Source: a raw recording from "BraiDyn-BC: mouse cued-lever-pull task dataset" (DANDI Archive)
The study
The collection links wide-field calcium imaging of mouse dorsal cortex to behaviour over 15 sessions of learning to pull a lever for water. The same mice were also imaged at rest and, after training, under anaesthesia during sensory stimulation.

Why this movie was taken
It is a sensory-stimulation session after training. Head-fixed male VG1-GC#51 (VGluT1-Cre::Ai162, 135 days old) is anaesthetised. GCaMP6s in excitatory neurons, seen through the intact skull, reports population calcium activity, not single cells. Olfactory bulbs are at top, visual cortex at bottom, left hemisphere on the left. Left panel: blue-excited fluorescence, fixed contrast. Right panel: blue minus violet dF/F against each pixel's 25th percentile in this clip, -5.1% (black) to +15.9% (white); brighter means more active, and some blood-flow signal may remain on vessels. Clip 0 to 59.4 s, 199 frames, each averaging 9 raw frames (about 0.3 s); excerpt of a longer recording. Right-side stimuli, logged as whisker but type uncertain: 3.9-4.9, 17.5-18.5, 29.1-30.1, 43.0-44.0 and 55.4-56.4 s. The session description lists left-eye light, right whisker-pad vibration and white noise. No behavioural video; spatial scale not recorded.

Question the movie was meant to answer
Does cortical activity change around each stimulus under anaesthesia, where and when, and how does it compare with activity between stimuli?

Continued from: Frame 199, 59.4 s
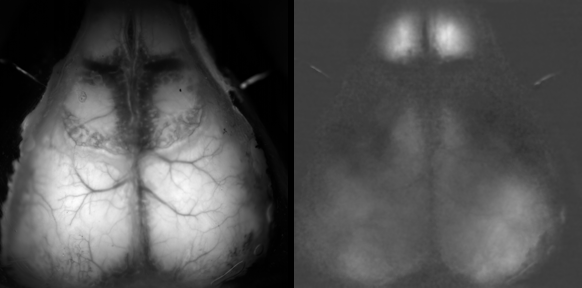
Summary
Excitatory cortical neurons in this anaesthetised mouse cycle between up states and down states, usually every few seconds. Recurrent, callosal and probably thalamic drive spreads each up state across both hemispheres; adaptation, synaptic depression and inhibition probably end it.

The first wave (about 0.9 s) began medially and ended frontolaterally. Others started in frontolateral cortex (from 12.9, 16.2 and 41.7 s) or paired parietal foci (35.7, 38.4 and 48.0 s), so the route was not fixed; a repertoire of routes is known under barbiturate anaesthesia (PMC5401891). At 23.1 s medial frontal and lateral cortex were strongly active while left visual cortex lagged. At 42.6 s the visual areas were silent islands within a frontolateral wave. Visual cortex also stayed active while other regions fell silent, as at 6.0 to 7.2 s and 31.8 s. By 59.4 s activity remained mainly in right posterior-lateral cortex.

The olfactory bulbs followed a slower course: high at the start, near reference by 14 s, high again before 29 s, low from about 41 to 54 s and high at the end.

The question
Activity did change around each stimulus, on top of strong spontaneous waves (0.9, 8.4, 23.1 and 39.9 s). Waves were already under way at stimuli 2, 3 and 4 and restarting at 5, yet cortex-wide activity peaked 0.5 to 0.7 s after every onset (4.5, 18.0, 29.7, 43.5 and 56.1 s), with left visual cortex gaining most, about 10% dF/F on average. Left visual cortex then dipped and rose again in all five trials (near 6.3, 20.1, 31.8, 45.6 and 58.2 s), 2.4 to 2.8 s after onset, when the rest of cortex was usually quiet or only restarting. When the five onsets are shifted together through the clip, only about 1 to 2% of shifts give left visual changes this large, so an evoked visual response with a late rebound is likely. Visual cortex also activated unstimulated, but as compact anterior foci (9.6 and 28.5 s), on both sides equally (53.4 s) or more weakly (24.3 s). Left barrel cortex showed no distinct response. In two other mice of this collection, left-eye light gave a similar two-stage response led by right visual cortex, so this pattern looks like right-eye light rather than whisker input; the log does not settle it. More trials, matched for cortical state at onset, are needed.

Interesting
1. The bulbs rise and fall over roughly 30 s, without following cortical waves or stimuli. Breathing, odour, arousal or slow blood-flow change could drive this. I am confident of the dissociation, but two cycles cannot establish a rhythm. Longer recordings with respiration, controlled odour and separate violet-channel traces would test it.

2. Visual cortex is partly uncoupled from the wave, sometimes skipped (42.6 s) and sometimes active alone (6.3 s). The solitary episodes follow stimuli at a steady delay, so thalamic rebound or reverberation within V1 may sustain them; late flash responses occur in awake mouse V1 (PMC4537103). The uncoupling is clear; the cause is a guess. Varying stimulus length and silencing visual thalamus would show whether the second peak follows onset or offset and where it arises.

3. Waves start from at least two territories, frontolateral and parietal, and at 48 s an early-silenced parietal region restarted first. Recovery from adaptation may set where the next wave begins. I am moderately sure of the multiple starts and unsure of the rule. Test whether local silence duration predicts onset across long recordings, then optogenetically silence one territory.

